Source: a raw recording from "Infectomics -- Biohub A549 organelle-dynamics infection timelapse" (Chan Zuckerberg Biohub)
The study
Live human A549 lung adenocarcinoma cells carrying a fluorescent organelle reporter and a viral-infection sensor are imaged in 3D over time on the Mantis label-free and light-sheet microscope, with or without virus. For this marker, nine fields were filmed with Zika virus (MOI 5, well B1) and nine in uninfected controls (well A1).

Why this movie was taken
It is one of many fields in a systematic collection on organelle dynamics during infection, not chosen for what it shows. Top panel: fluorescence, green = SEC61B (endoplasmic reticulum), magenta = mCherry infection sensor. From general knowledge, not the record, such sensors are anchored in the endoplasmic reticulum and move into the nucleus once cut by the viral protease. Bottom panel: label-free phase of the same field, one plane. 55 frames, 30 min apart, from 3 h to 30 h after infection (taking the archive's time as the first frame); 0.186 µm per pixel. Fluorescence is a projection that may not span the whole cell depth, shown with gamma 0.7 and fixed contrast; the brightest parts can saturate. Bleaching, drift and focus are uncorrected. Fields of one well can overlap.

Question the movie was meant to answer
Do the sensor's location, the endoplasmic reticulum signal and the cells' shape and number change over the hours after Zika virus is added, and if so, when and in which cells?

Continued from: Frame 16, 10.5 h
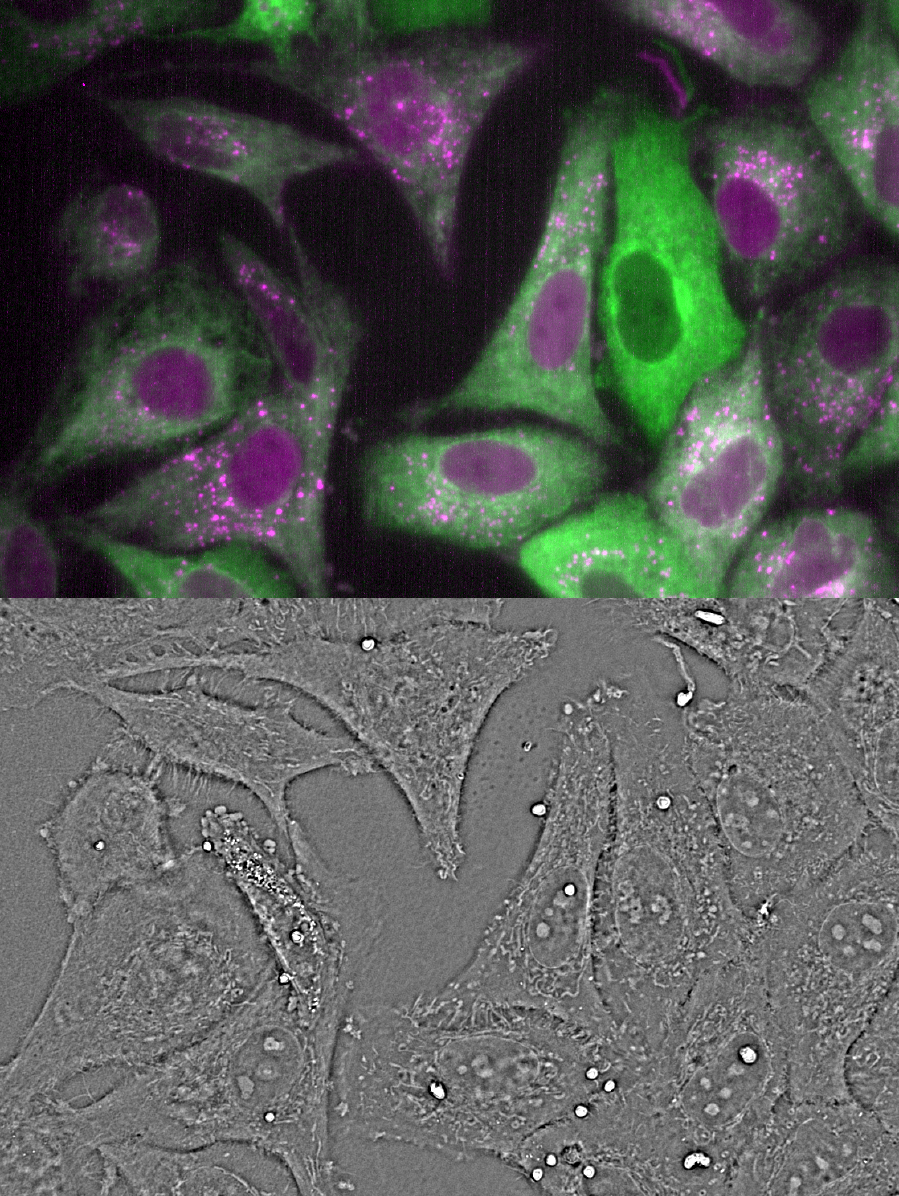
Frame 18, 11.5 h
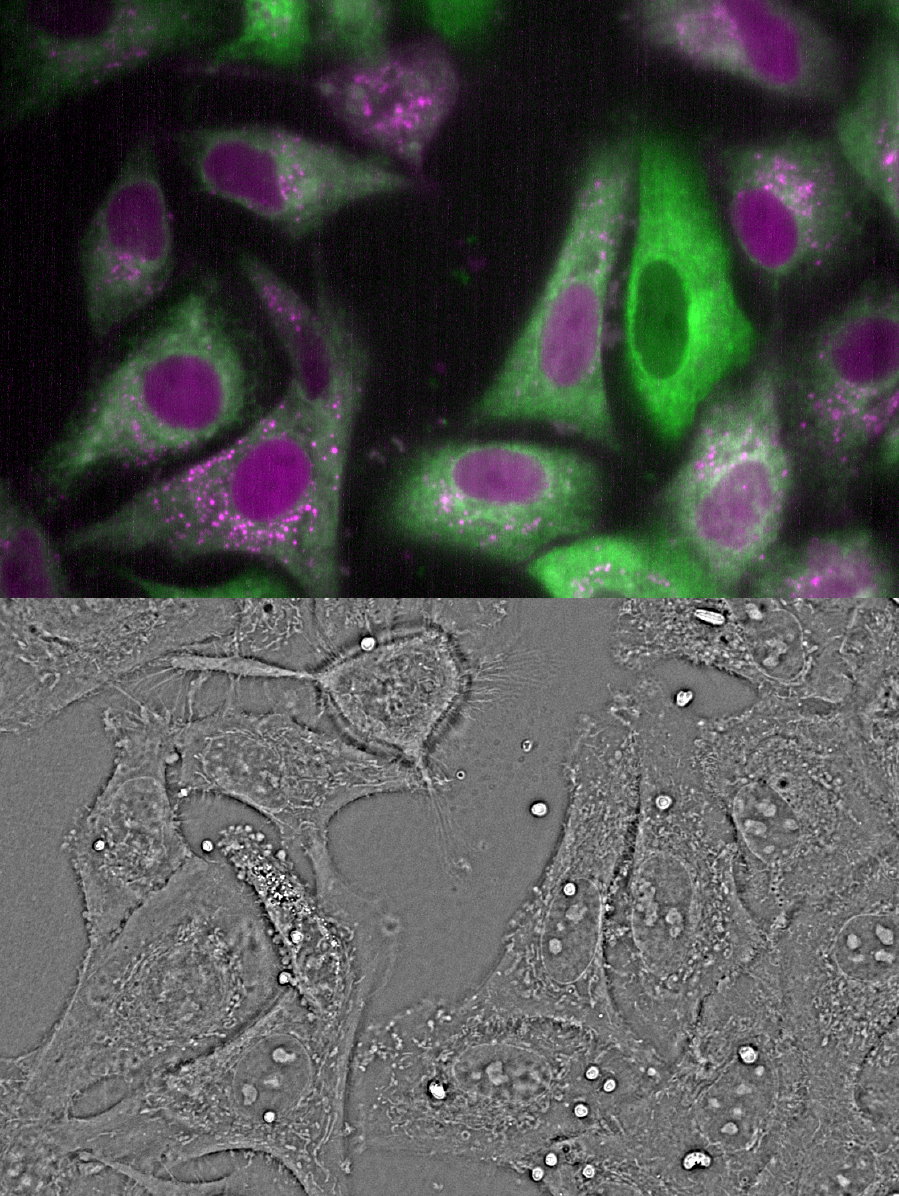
The upper cell enters mitosis, so its blurred nuclear boundary at 10.5 h was probably an early sign of nuclear envelope breakdown rather than only focus. It is still spread at 11.0 h and has pulled in sharply by 11.5 h, leaving retraction fibres and a long tail along its old outline. mCherry no longer forms a distinct nucleus there but is diffuse through the rounded cell, as expected if the nuclear pool mixes with cytoplasm.

The two upper-left daughters show the reverse: both have spread, and mCherry fills their smooth new nuclei, visibly above the cytoplasm. Such rapid refilling suggests soluble, import-competent mCherry rather than out-of-focus ER sensor; a related reporter carries a nuclear localisation signal for this purpose (PMC9640912). Nuclear mCherry is about twice the cytoplasm in the right-hand cell and half above it in the triangular and spindle cells, while the middle-left cell is steady at about 1.3 times.

Uninfected nuclei have not filled by this time, although controls also divide, so cleavage by viral protease is now the best explanation for the freed pool. The brightest cell's nucleus stays low in mCherry, but so does its cytoplasm. Its juxtanuclear ER patch persists without much growth.

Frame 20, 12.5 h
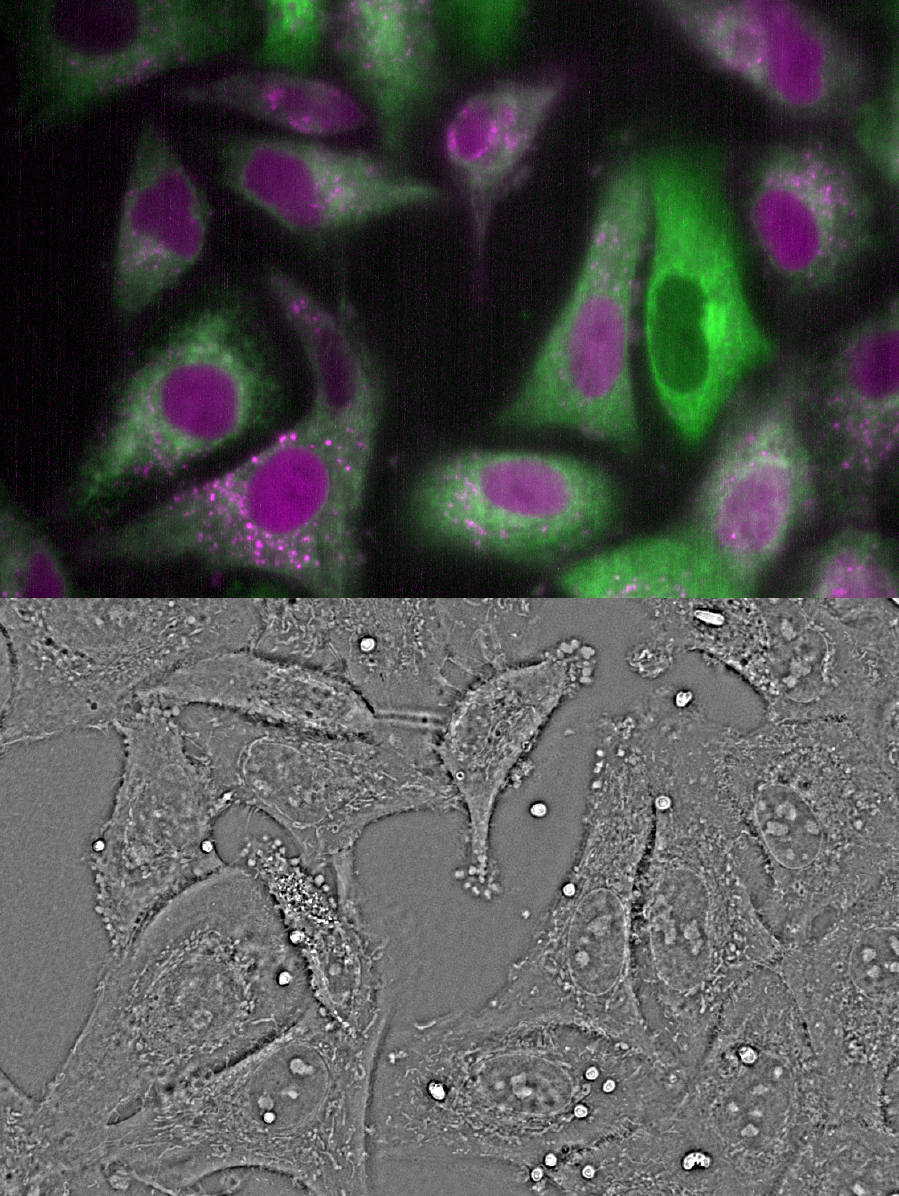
The upper cell completes division, confirming the mitosis inferred at 11.5 h. Two rounded daughters are present by 12.0 h, and by 12.5 h both have stretched into spindles, the left one along its mother's old tail. Fine strands still join them, either an intercellular bridge awaiting abscission or leftover retraction fibres. Diffuse mCherry already fills the right daughter's re-formed nucleus, about twice as bright as its cytoplasm, with puncta crowded around it, supporting a soluble sensor pool that new nuclei import.

The brightest cell's juxtanuclear ER patch stands out more by 12.5 h, pressed into the nuclear indentation, but mostly because the rest of its ER dims while the patch stays nearly as bright; active consolidation is therefore uncertain. A viral replication site is plausible, and its mCherry-poor nucleus says little because the whole cell contains little sensor. In the more compact daughter of the earlier upper-left division, the nucleus becomes notched, perhaps from a juxtanuclear organelle or post-mitotic reshaping.

Elsewhere nuclear mCherry keeps climbing relative to cytoplasm, from about 1.2 to 1.6 times in the oval cell below the triangular cell and from 1.6 to 1.9 in the triangular cell. No cell is visibly dying.

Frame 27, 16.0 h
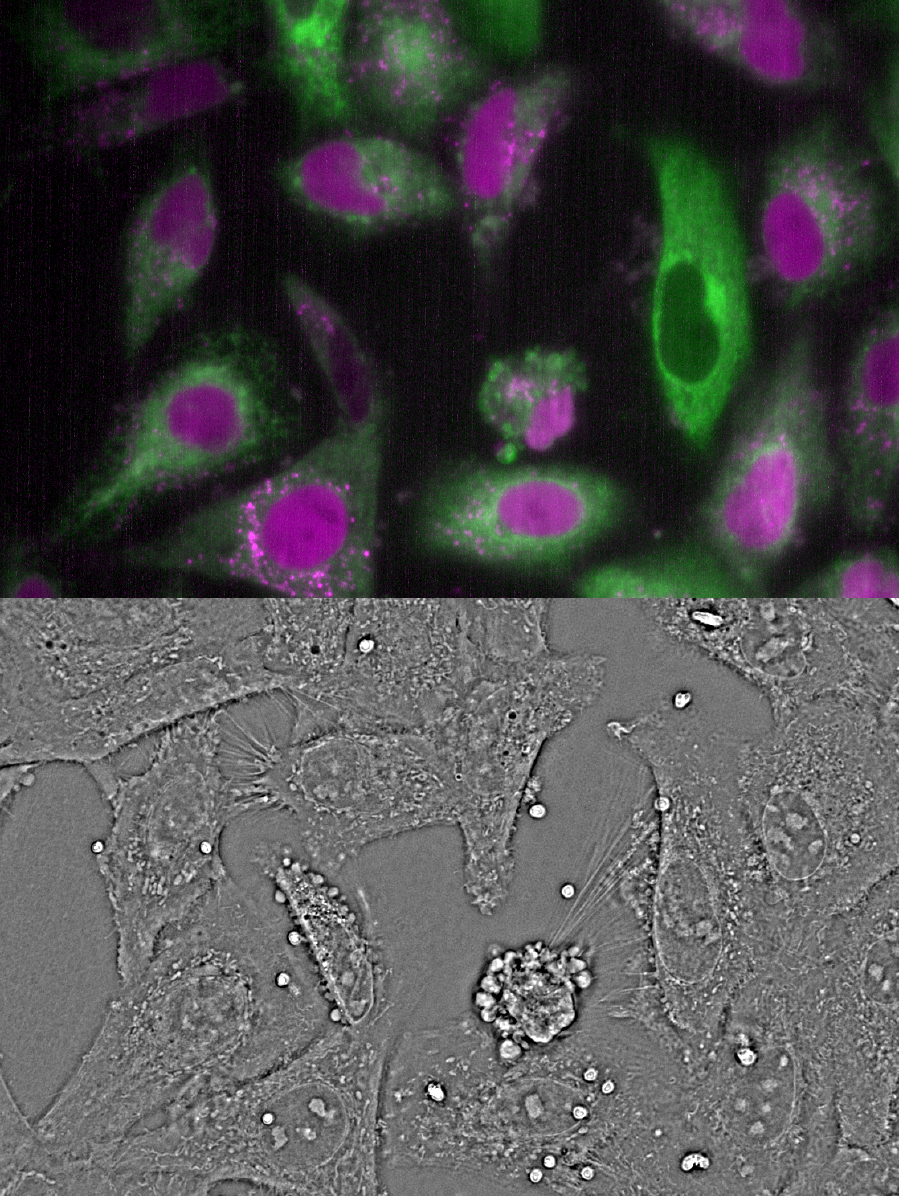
The triangular cell dies abruptly, the first death seen here, with features of apoptosis. At 15.5 h it is still spread with a smooth nucleus; by 16.0 h it has collapsed into a blebbing ball, leaving retraction fibres along its old footprint. In apoptosis, caspases activate ROCK-driven actomyosin contraction, which probably drives the blebs; SEC61B shows ER filling many of them. The nucleus is shrunken and angular yet still holds concentrated mCherry, which argues against mitosis and early lysis. Its sensor was strongly activated beforehand, with nuclear mCherry about 2.5 times the cytoplasm. Two uninfected fields imaged the same way show no such collapse by this time, so Zika is a plausible trigger, but neighbours with equal nuclear mCherry survive and one death cannot settle it.

Nuclear mCherry rises further across most cells, reaching about 1.7 to 2.8 times cytoplasm by 15.5 h, consistent with continued cleavage; uninfected nuclei remain below or near their cytoplasm. The brightest SEC61B cell still excludes its sparse sensor, and its ER patch persists without clear growth. The granular cell, whose sensor signal is faint, now carries rounded blebs along its margin, an early sign of distress. The upper pair have lost their visible connecting strands and moved apart, suggesting completed separation.

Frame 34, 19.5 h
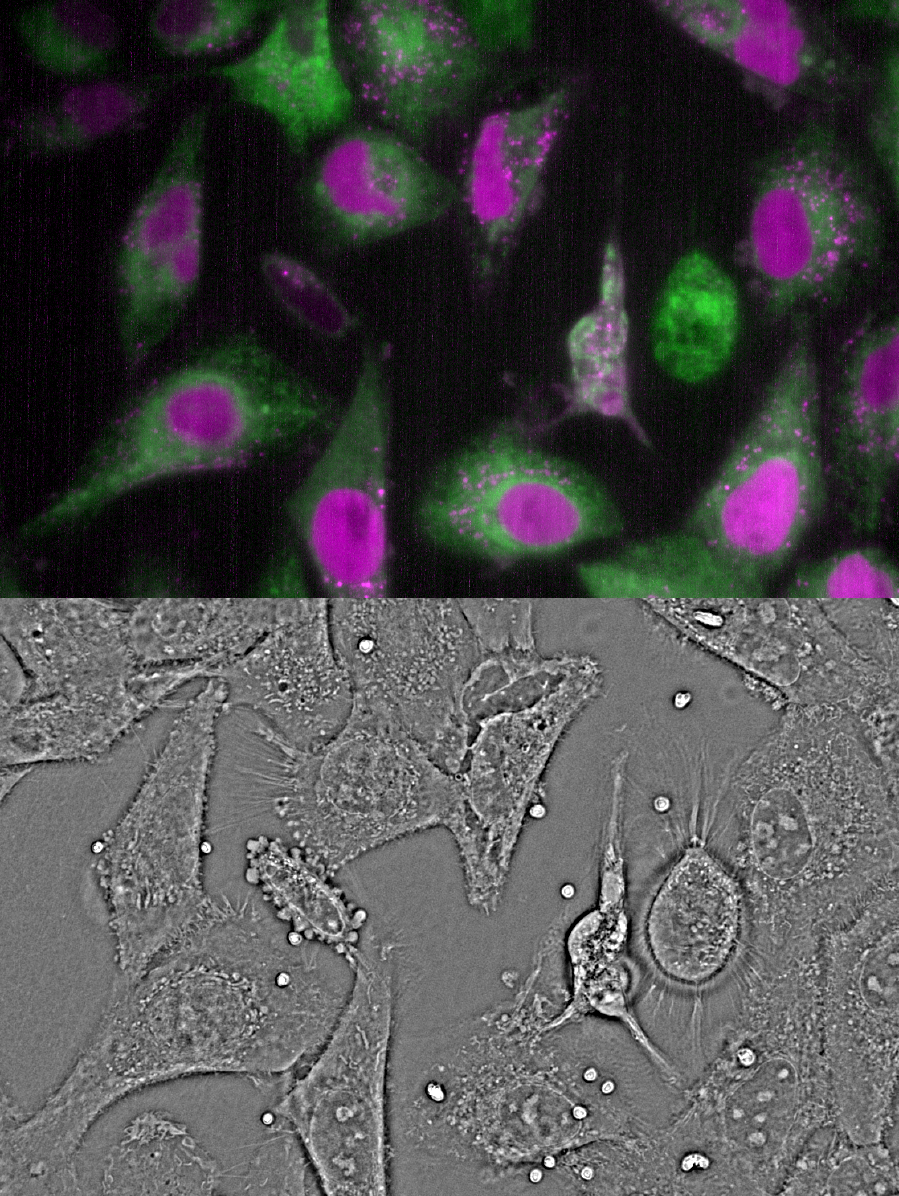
The brightest SEC61B cell is probably entering mitosis. It is still spread at 18.5 h; by 19.0 h it narrows as ER invades its nuclear space, and by 19.5 h it is a smooth, unblebbed round cell held by retraction fibres, with patchy ER around dark gaps. Its juxtanuclear ER patch breaks up with this reorganisation. The patch remains ambiguous between a viral site, centrosomal crowding and SEC61B overexpression, since this cell's sensor is too sparse to report infection. Another cell, at the upper-left edge, divides: still flat at 17.0 h, it has rounded by 17.5 h and is two daughters by 18.0 h.

The triangular cell continues to die: blebbing breaks it into clusters by 17.0 h and its concentrated nuclear mCherry disperses, consistent with nuclear fragmentation. By 18.0 h the small blebs give way to larger lobes, and the remnant then settles into a compact body with thin spikes. Retained reporter argues against complete lysis.

Nuclear mCherry is now about three to six times the cytoplasm in most tracked survivors. In the upper cell, dense ER fills a deep notch in the mCherry-rich nucleus; flaviviruses gather ER into perinuclear replication compartments (PMC10754076), so this is a better viral candidate. The large lower-left cell retracts into a narrow wedge, while the granular cell shortens with larger blebs, a sign of worsening distress.

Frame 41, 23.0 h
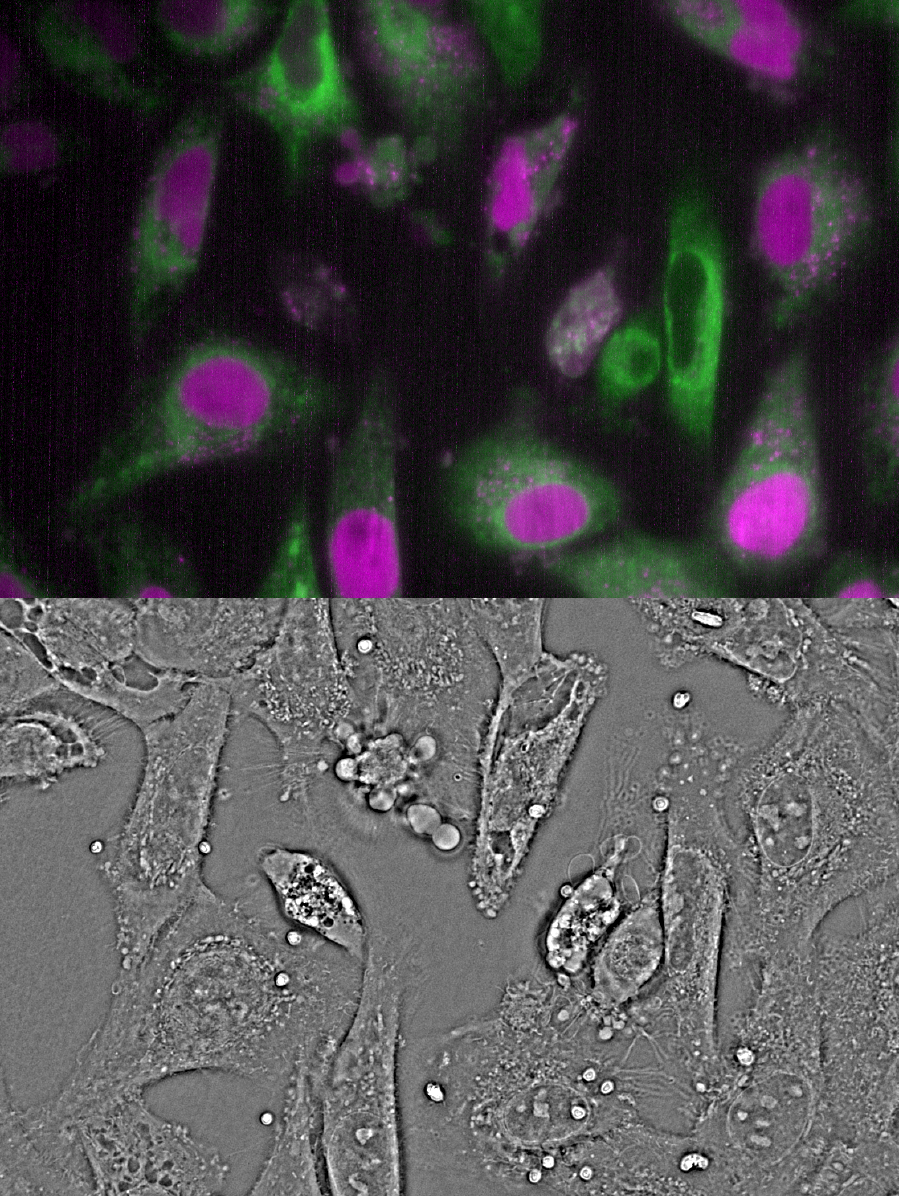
The brightest SEC61B cell completes division, confirming the mitosis inferred at 19.5 h. It stays round through 20.5 h, becomes irregular by 21.0 h and is two cells by 21.5 h, about two hours after it first looked fully round and slower than the other mitoses here. ER outlines both new nuclei, but mCherry does not fill them, unlike the upper-left daughters' nuclei. Passing through mitosis therefore does not by itself fill nuclei with mCherry; uninfected cells also divide and keep nuclei dimmer than cytoplasm. This lineage contains so little sensor that cleavage could go unseen. The daughters differ sharply: one spreads with a long nucleus while its sister stays compact, perhaps from delayed spreading or unequal division.

The upper cell with the indented, mCherry-rich nucleus dies abruptly: still spread at 22.5 h, with nuclear mCherry over five times cytoplasm, by 23.0 h it has broken into large blebs, with mCherry condensed into small bodies, consistent with apoptosis. The already blebbed granular cell collapses by 20.5–21.0 h, then becomes a compact, vacuolated remnant. Its nucleus never showed strong mCherry, so death does not track sensor activation simply, though its sensor was faint throughout. Two uninfected fields show cells rounding and dividing but no such collapse, which favours Zika as a contributor.

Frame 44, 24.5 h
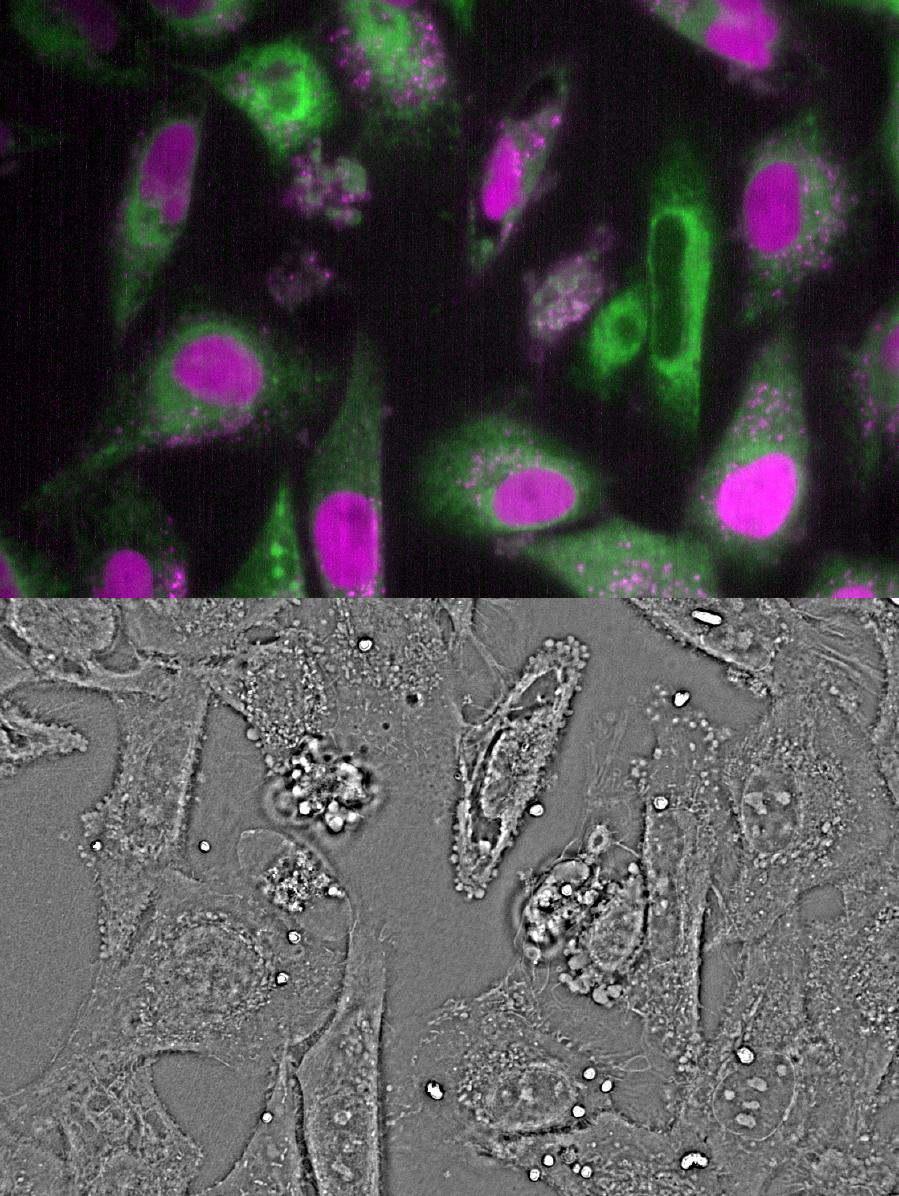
The dying cells move into later stages of breakdown. The upper apoptotic cell loses its large blebs by 23.5 h and becomes a tight cluster of small vesicles, while its mCherry scatters from a few condensed bodies into granules, consistent with fragmentation into apoptotic bodies. The granular cell's compact remnant keeps its dense, refractile look through 24.0 h, then abruptly pales at 24.5 h beneath a thin membrane blister. It has probably lost membrane integrity and leaked its contents, as in secondary necrosis when no phagocyte clears the corpse.

The narrow cell with an mCherry-rich nucleus looks increasingly stressed: its margin is beaded, its nucleus narrows, and voids lacking ER signal stand out near its ends, matching clear spaces in phase. Zika can induce ER-derived vacuoles in other cells (PMC6971992), but thin or detached regions could look similar. The upper SEC61B-bright cell also contracts, and its ER closes around a smaller nuclear space.

The compact SEC61B-rich daughter begins to bleb at its margin by 24.0 h. Its long sister still excludes mCherry while neighbouring nuclei hold three to four times their cytoplasm, but sparse sensor in this lineage makes that difference a poor measure of who is infected.

